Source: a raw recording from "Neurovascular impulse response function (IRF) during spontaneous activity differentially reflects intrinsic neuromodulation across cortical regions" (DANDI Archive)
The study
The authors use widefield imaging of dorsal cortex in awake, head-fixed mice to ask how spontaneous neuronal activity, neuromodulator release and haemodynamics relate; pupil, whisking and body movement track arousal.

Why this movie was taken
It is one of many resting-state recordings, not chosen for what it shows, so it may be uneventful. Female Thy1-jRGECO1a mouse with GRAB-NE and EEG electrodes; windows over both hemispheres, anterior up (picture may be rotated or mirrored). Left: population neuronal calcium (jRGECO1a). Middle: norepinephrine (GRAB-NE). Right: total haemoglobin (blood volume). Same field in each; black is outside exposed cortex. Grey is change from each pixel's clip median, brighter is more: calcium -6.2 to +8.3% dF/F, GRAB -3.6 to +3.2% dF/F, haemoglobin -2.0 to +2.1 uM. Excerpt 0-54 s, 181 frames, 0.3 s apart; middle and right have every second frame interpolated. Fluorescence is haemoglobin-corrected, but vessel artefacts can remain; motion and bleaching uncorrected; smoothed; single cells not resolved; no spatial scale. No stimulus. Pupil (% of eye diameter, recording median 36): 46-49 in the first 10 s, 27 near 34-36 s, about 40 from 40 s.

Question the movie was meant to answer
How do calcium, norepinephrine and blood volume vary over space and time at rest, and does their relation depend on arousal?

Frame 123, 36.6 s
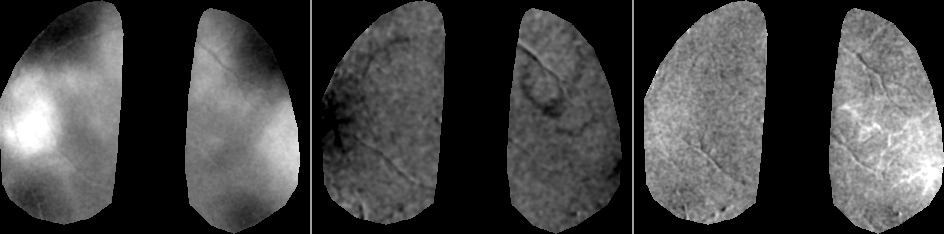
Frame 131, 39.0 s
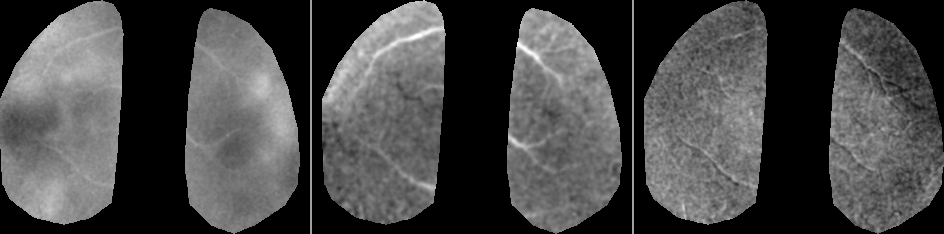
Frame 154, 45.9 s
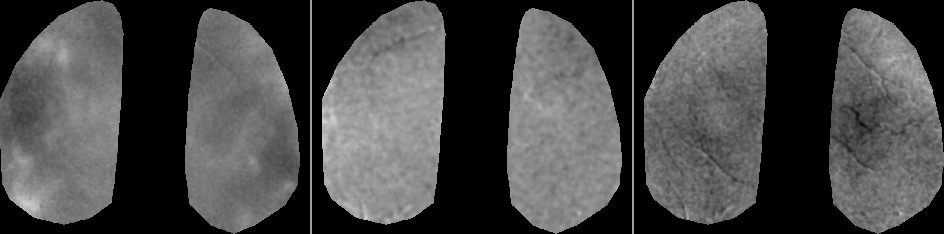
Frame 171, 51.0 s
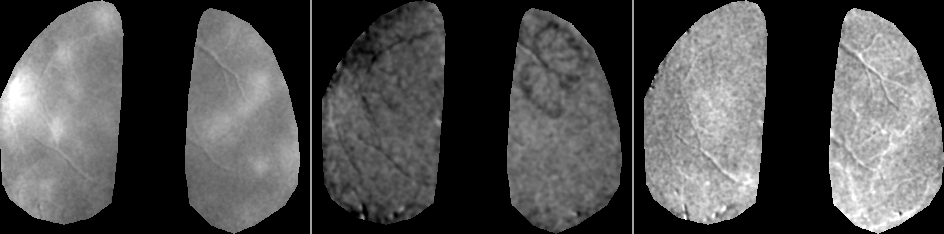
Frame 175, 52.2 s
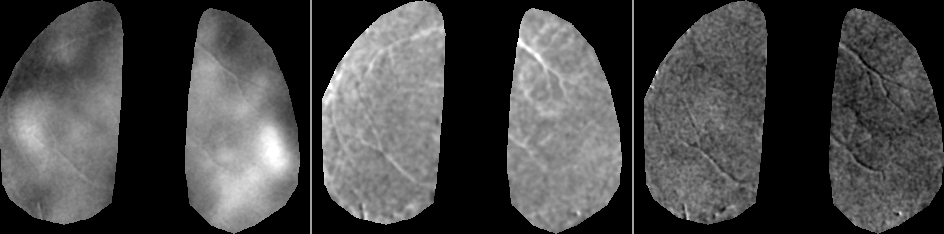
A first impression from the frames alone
Artery-only blood loss while GRAB-NE is modestly raised and free of vessel artefact. At 43.2 s (a measured frame) only the tortuous tree darkens in total haemoglobin. The smooth veins that dominate the suspect events at 7.8 and 41.4 s hardly stand out. GRAB-NE is modestly raised from 42.6 to 43.8 s without bright vessels, so the usual optical signature is missing. By 44.7 s the tree is back near its median or slightly bright. Inference: this is the clip's cleanest candidate for noradrenergic constriction of pial arteries. Central neurons had been subdued, so lost vasodilator drive is the main rival. Lateral neurons fire strongly on both sides at 43.2 s, too late to cause the loss.

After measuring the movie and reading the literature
Brief arterial blood dip follows a neural lull
In a resting mouse, blood content in a tree of surface arteries fell for about two seconds just after nearby neurons went from a burst to a lull; the noradrenaline signal did not lead such falls consistently, although it was often high at the same moment.

First, what could not be tested: no intervention, no raw optical channels, no breathing or pulse, and haemoglobin only every 0.6 s. Cause is therefore inferred. The mutant-sensor control came out against my optical explanation of the GRAB signal: it lacks the strong same-sample link with haemoglobin, though it differs in strain and indicators.

What is seen is a real dip. With an artery mask built from other parts of the clip, artery contrast reaches -0.49 uM at 43.2 s, the lowest of the clip, beyond the displaced-mask null, with no unusual motion.

Two details of the first reading fail. The loss is not artery-only: tissue and veins fall by about 1.6 uM between 42.0 and 43.2 s, the artery by 2.3. And GRAB is high one sample before and after, but slightly below its median at the deepest sample.

Neurons went from a burst (98th percentile of calcium at 40.8 s) to a lull (9th at 42.6 s). This is the usual order: calcium is low shortly before 11 of 12 artery dips in three movies of this mouse and 5 of 5 in a second mouse, while GRAB is raised beforehand in 6 of 12 and 4 of 5. Calcium history predicts held-out artery contrast with r 0.46-0.68, above all circular shifts, and 0.62 in the second mouse. Earlier GRAB adds nothing consistent. A like fall at 45.6 s has GRAB below its median.

Against my reading: calcium predicts only a quarter of the depth, slightly late, and leaves the clip's largest negative residual here. Mean calcium over the previous 2 s was not low. GRAB at the dip itself is above its mean in 8 of 12 and 5 of 5, and same-sample GRAB improves prediction. Vessel-shaped crosstalk is weak in this clip (-0.17). Very fast or slow noradrenergic action is thus open, as are systemic changes: left artery plus global haemoglobin explain 59% of artery contrast.

My reading (about 60%) is ordinary neurovascular coupling: arteries widened by a burst narrow when activity drops. Evoked dilation followed by arteriolar constriction is published (PMC4933561), and the record already combines calcium with noradrenaline. What remains is a description of arterial dips in two mice. Matched mutant-sensor mice, full-rate data and receptor blockade would decide. As a single event it is not evidence of noradrenergic constriction.

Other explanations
1. Noradrenergic constriction (about 15-20% as main cause). For: GRAB is above mean at 8 of 12 dips in this mouse (+0.54 z, p 0.02) and 5 of 5 in the second; it is high one sample before this event; after removing calcium, artery contrast is weakly negative with GRAB 0.6 s earlier in 3 of 3 movies (-0.22, -0.12, -0.05). Against: GRAB 0.6-1.2 s before dips is above mean in only 6 of 12 (mean -0.14 z, p 0.70); earlier GRAB adds nothing to calcium in held-out movies for arteries (0.45/0.69/0.44 versus 0.46/0.68/0.46); at 0.6 s the reverse order (haemoglobin first) is as strong or stronger in 2 of 3; frame 153 has a like fall without raised GRAB. Action within 0.6 s or a slow tone effect is not excluded.
2. Residual haemoglobin absorption in GRAB, or a shared fast cause, for the same-sample GRAB link (about 55%). For: GRAB versus haemoglobin is -0.54, -0.68, -0.69 and -0.51 at zero lag in 4 of 4 GRAB-NE movies, haemoglobin-first being the stronger side in all four. Artery-shaped GRAB contrast moves against artery haemoglobin (-0.17, -0.54, -0.28, -0.32). Against: in the main clip that vessel-shaped link is weak (-0.17), weaker than with vessel-free GRAB (-0.55); the mutant sensor shows only -0.09 at zero lag, in a different strain without jRGECO1a.
3. Systemic event (breathing, pressure; about 20% for unexplained depth). For: tissue, veins and the other hemisphere fall; dips at 43.2, 45.6, 48.0 s. Left artery plus global haemoglobin explain 59% of artery contrast. Against: -1.8 SD remains at frame 145. Breathing and pulse not recorded here.
4. Motion or noise (about 5%): motion score ordinary, displaced-mask null exceeded.

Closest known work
Nearest opened: dataset record 001543: same recordings; calcium plus NE explain haemodynamics. What is left: only a description of dips in an arterial tree and their timing, not a new principle.
PMC4933561 (opened, excerpts): arteriole dilation then constriction after sensory stimuli; inhibitory neurons constrict through NPY-Y1. Same: constriction follows activity. Differs: evoked, single arterioles, two-photon.
PMC4922613 (opened, excerpts): local plus global haemodynamic components, the global one tracking pupil; a noradrenergic part suggested. Differs: no NE sensor, arteries not separated.
PMC12516802 (opened, excerpts): review of the locus coeruleus and brain vessels, NE vasoconstriction redistributing flow.
PMC11177117 (opened, excerpts): similar imaging system with haemoglobin correction of green fluorescence; acetylcholine.
PMC7481125 (search abstract only): pial artery dilation in awake mice.
PMC3519408: could not be opened.

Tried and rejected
First-component vein mask: edge pairs, a motion sign, so a separate vein component was used. Mutant sensor as proof of crosstalk: the strong zero-lag link was absent. Tissue instead of artery as target: earlier GRAB changed held-out r from 0.51/0.58/0.31 to 0.51/0.54/0.33, no consistent gain. Other dip thresholds: z -1.0 (n 24) calcium low in 18, earlier GRAB raised in 13; z -1.5 (n 7) 6 and 4. The second mouse's artery mask is from a mixed component, so less secure.
Could data preparation have made it? Subtracting each pixel's median only shifts zero; 8-bit scaling saturates about 0.2% of pixels. The 0.6 s sampling cannot order events faster than that and can alias breathing and pulse. A 54 s excerpt gives few dips. Haemoglobin correction of fluorescence can leave a false GRAB rise and may touch calcium as well; raw channels were not available.

